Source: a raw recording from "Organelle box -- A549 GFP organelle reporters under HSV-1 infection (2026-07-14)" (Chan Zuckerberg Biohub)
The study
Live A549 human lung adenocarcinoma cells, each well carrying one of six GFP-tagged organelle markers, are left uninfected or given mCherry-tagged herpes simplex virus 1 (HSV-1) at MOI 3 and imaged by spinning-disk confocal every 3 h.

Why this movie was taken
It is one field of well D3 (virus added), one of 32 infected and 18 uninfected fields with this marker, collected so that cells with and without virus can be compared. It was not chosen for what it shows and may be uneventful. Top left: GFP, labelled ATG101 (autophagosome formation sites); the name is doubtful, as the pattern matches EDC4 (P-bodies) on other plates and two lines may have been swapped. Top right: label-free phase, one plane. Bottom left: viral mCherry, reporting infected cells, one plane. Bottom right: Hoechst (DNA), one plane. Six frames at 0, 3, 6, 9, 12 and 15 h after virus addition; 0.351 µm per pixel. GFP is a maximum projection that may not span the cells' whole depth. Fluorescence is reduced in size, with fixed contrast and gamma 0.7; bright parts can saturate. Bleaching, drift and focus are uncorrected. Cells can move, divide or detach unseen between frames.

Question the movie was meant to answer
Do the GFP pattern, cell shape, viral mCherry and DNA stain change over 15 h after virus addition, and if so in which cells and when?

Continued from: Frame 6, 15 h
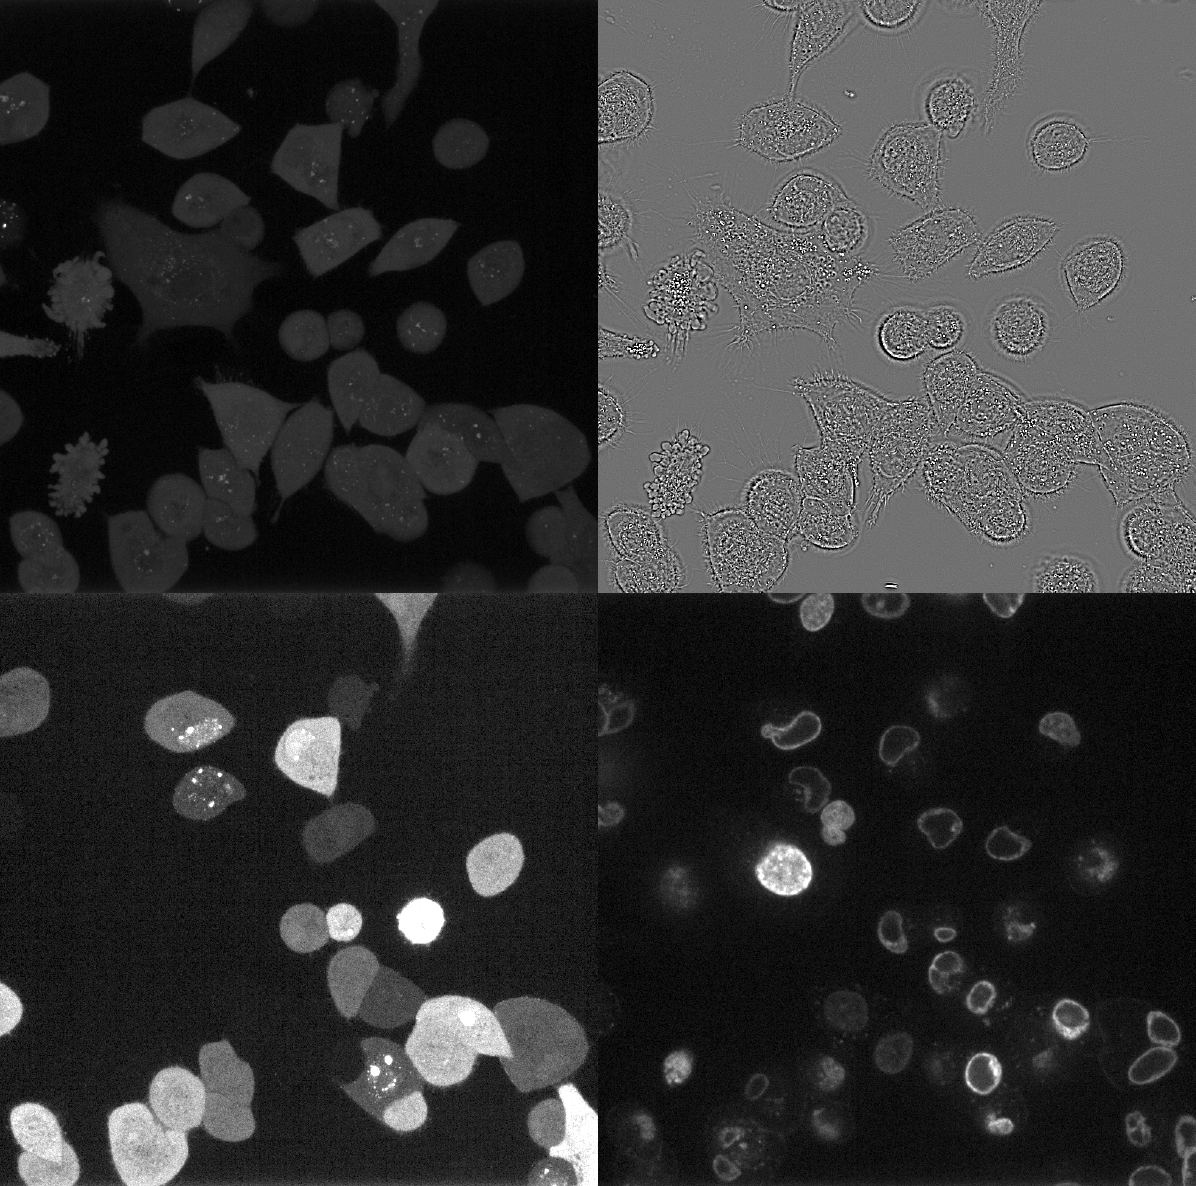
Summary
HSV-1 delivers its DNA to the nucleus, expresses its genes in a cascade and builds replication compartments that typically displace host chromatin. At 0 h the A549 cells formed a mostly spread sheet with GFP puncta, textured nuclei and no detectable mCherry. By 3 h several cells had rounded and many had retracted, still without mCherry. Viral expression became detectable in about six cells at 6 h, eighteen or so at 9 h and close to thirty at 12 h; by 15 h most positive cells were intensifying, with few newcomers. This spread of onset times probably reflects differences in viral dose and cell state, although secondary spread is possible.

From 6 h, and commonly from 9 h, chromatin withdrew to the nuclear rim. Fine nuclear-region mCherry dots at 9 h gave way to larger foci by 12 h, as expected if compartments grow and merge (as seen with tagged ICP4, PMC6832731). The sheet separated into rounded or retracted cells, some of which later became angular again. Two cells that were already knobbly at 0 h stayed mCherry-negative, blebbed heavily and were probably dying.

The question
Largely answered, except for the puncta. mCherry changes clearly, from undetectable at 0 and 3 h to widespread at 12 and 15 h; three uninfected fields stay dark. DNA changes clearly too: many positive cells have hollow nuclei from 9 h, though the spindle cell's is hollow at 12 and 15 h without mCherry. Uninfected nuclei keep their texture and some cells divide, whereas no mitosis was seen here. Shape changes by 3 h, before the reporter. Cells cover 76% of this field at 0 h and about 41% at 15 h, and two other infected fields shrink likewise, while uninfected sheets expand; retraction is therefore tied to infection across the field, although single negative cells could still be rounding from stress. Diffuse GFP falls about 30 to 45% by 15 h in three infected fields but not in the uninfected ones, so bleaching does not explain it; viral host shutoff, which degrades host mRNA (PMC7925104), could. GFP puncta thin out in both conditions, more in uninfected cells, so the loss is not caused by the virus; focus and cell rounding limit finer comparison. If the marker is EDC4, published work reports few, enlarged P-bodies or none in HSV-1-infected A549 cells at 12 h (PMC10374626), whereas several positive cells here keep puncta at 15 h. The marker's identity remains unresolved.

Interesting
1. mCherry appears in two arrangements that are not exclusive. The open-edge sphere filled diffusely and saturated without visible foci, while other cells first showed nuclear-region dots at 9 or 12 h, then large foci. One of these dotted cells later filled brightly, and the teardrop cell was bright with foci that then vanished, so the arrangements may be stages of one programme sampled too coarsely. Identify the tagged protein, image more often and stain for ICP8.

2. The spindle cell's chromatin moved to the rim by 12 h and stayed there without detectable mCherry at 15 h. Because hollow nuclei were not seen in uninfected fields, it is probably infected: chromatin may be remodelled before the reporter accumulates, or infection may stall before late expression. Confidence is moderate, from one cell and one plane. Stain for ICP4, ICP8 and viral DNA.

3. The very large, spread cell stayed mCherry-negative through 15 h while most neighbours turned positive. Size alone is an unlikely reason: another broad, spread cell in the same well was among the first and brightest positives, and in HeLa cells size does not correlate with HSV-1 gene expression (PMC10374626). It may restrict infection through its cell state or probable high DNA content, or simply be late. Confidence is low. Relate nuclear size and DNA content to infection across all fields, and count incoming genomes.

